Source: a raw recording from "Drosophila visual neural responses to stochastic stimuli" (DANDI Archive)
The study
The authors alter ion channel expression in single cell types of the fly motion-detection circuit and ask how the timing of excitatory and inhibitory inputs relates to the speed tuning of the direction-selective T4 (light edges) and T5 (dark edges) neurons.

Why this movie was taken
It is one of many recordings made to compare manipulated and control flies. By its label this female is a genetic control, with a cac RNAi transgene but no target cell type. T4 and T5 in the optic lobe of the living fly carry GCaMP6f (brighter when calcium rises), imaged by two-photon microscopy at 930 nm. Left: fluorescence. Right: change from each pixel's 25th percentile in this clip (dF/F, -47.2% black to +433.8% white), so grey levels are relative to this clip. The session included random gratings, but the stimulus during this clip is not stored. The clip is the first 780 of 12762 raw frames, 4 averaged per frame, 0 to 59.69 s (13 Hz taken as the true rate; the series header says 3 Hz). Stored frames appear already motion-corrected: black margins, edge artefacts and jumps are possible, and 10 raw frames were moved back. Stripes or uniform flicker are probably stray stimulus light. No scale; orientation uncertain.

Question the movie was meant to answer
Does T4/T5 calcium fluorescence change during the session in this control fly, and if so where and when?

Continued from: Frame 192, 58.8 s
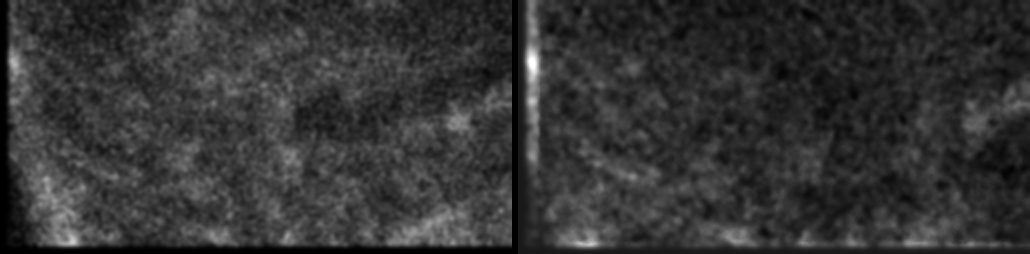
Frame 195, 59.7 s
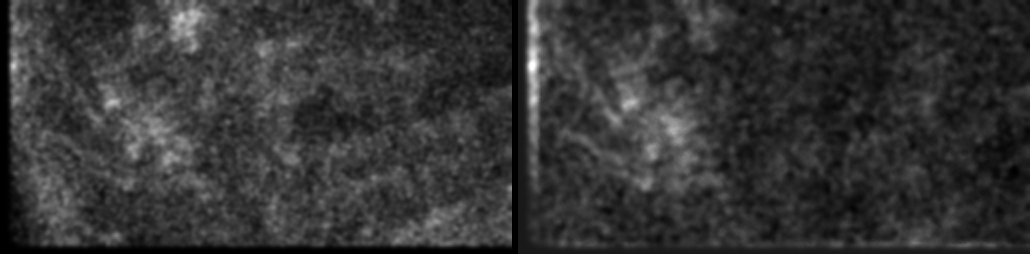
T4/T5 activity passes from the side border to neurites inward of the opposite margin, repeating the order of the first bout. Border neurites fade by 59.4 s as their calcium clears. A small focus, faint at 59.1 s, brightens in place by 59.4 s, beside the site that stayed weakly active during the quiet stretch. It is the same place that lit up at 10.8 and 23.1 s, just before each outward sweep. By 59.7 s a broader group toward the neuropil's centre joins it, as at 11.1 s. Calcium entry spreading across neighbouring neurites, perhaps successive columns, fits this better than a focus jump, and it may be the start of a third outward sweep.

The curved strand and a second thin process are also clear, probably labelled neurites with some calcium. The upper-edge neurites brighten at 59.7 s to about 100% dF/F, as they did at 11.1 s, which adds to the match.

The recurrence about 48.6 s later at the same sites strengthens the case for a cyclic stimulus, although no stimulus record confirms it. The clip ends before any outward travel can be seen and before this response clears.

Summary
T4 and T5 neurons compare delayed excitatory and inhibitory inputs from neighbouring points in visual space, so motion in one direction drives calcium into their neurites. GCaMP6f reports this here as brief local rises that travel across the neuropil, as a pattern crossing successive receptive fields would cause. After early patches faded by 1.2 s, a bout began at 8.3 s and swept outward, from inward of the far margin to the side border, at 10.8 to 13.2 s. A weaker sweep repeated that path at 22.8 to 25.5 s. Two sweeps then ran the opposite way, inward from the side border, at 32.6 to 35.4 s and 44.9 to 47.4 s. From 57.2 to 59.7 s the opening steps of the first bout returned, about 48.6 s later. The gaps alternated between a raised state held at several sites (about 13 to 23 s and 36 to 44 s) and quiet (about 4 to 8 s, 26 to 32 s and 50 to 57 s). Tissue movement probably added to some steps.

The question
Yes. Fluorescence changes strongly and locally, in travelling bouts about 12 s apart. Peaks of about 200 to 430% dF/F occur along the lower oblique strip (12.0 to 13.2 s, 24.3 s), at the side border (13.2, 19.1, 25.2, 32.9 and 45.2 s), in the strip below the dark gap (33.2 to 34.2 s, 45.5 to 46.2 s), in the far corner (11.7 to 12.3 s, 34.2 to 34.8 s), at the upper edge (35.1 to 36.3 s) and inward of the far margin (59.4 to 59.7 s). The onset at 32.6 s, in an aligned field, and the repeat of each sweep are the best evidence for calcium; 11.7 s is the weakest frame. The uniform part of the raised states also appears outside the tissue, so it is probably partly stray stimulus light. Three other control recordings show bouts at nearly the same times, so locking to a shared stimulus is likely, but the stimulus itself, speed tuning, layer identity and any effect of the transgene cannot be judged from this clip.

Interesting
1. The pattern looks like a four-part cycle of about 49 s if 13 Hz is correct: two outward sweeps, two inward sweeps, then the start again. Another laboratory opens its T4/T5 recordings with light and dark edges moving in four directions to identify cells (PMC13211874); a similar series would fit, with one edge of each pair brightening the screen and the next darkening it. I am fairly sure of the repetition, less sure of this cause. Test it against the stimulus log over all 12762 frames.

2. Outward sweeps use a lower oblique strip and inward sweeps a strip nearer the dark gap. Lobula plate layers are known to separate T4/T5 terminals by direction (PMC6338461), so these may be two layers with opposite preferences. Confidence is moderate, because a sliding focal plane could shift the strips. Volumetric imaging with a calcium-insensitive red marker, during bars of known direction, would test it.

3. Some groups stay active for about 10 s after the first sweep of each pair, at largely the same sites both times. They could be responding to a steady bright screen, to unseen local motion, or could lie where the focus differs. Confidence in the repeat is good, in the cause low. Full-field light and dark steps without motion would separate these.

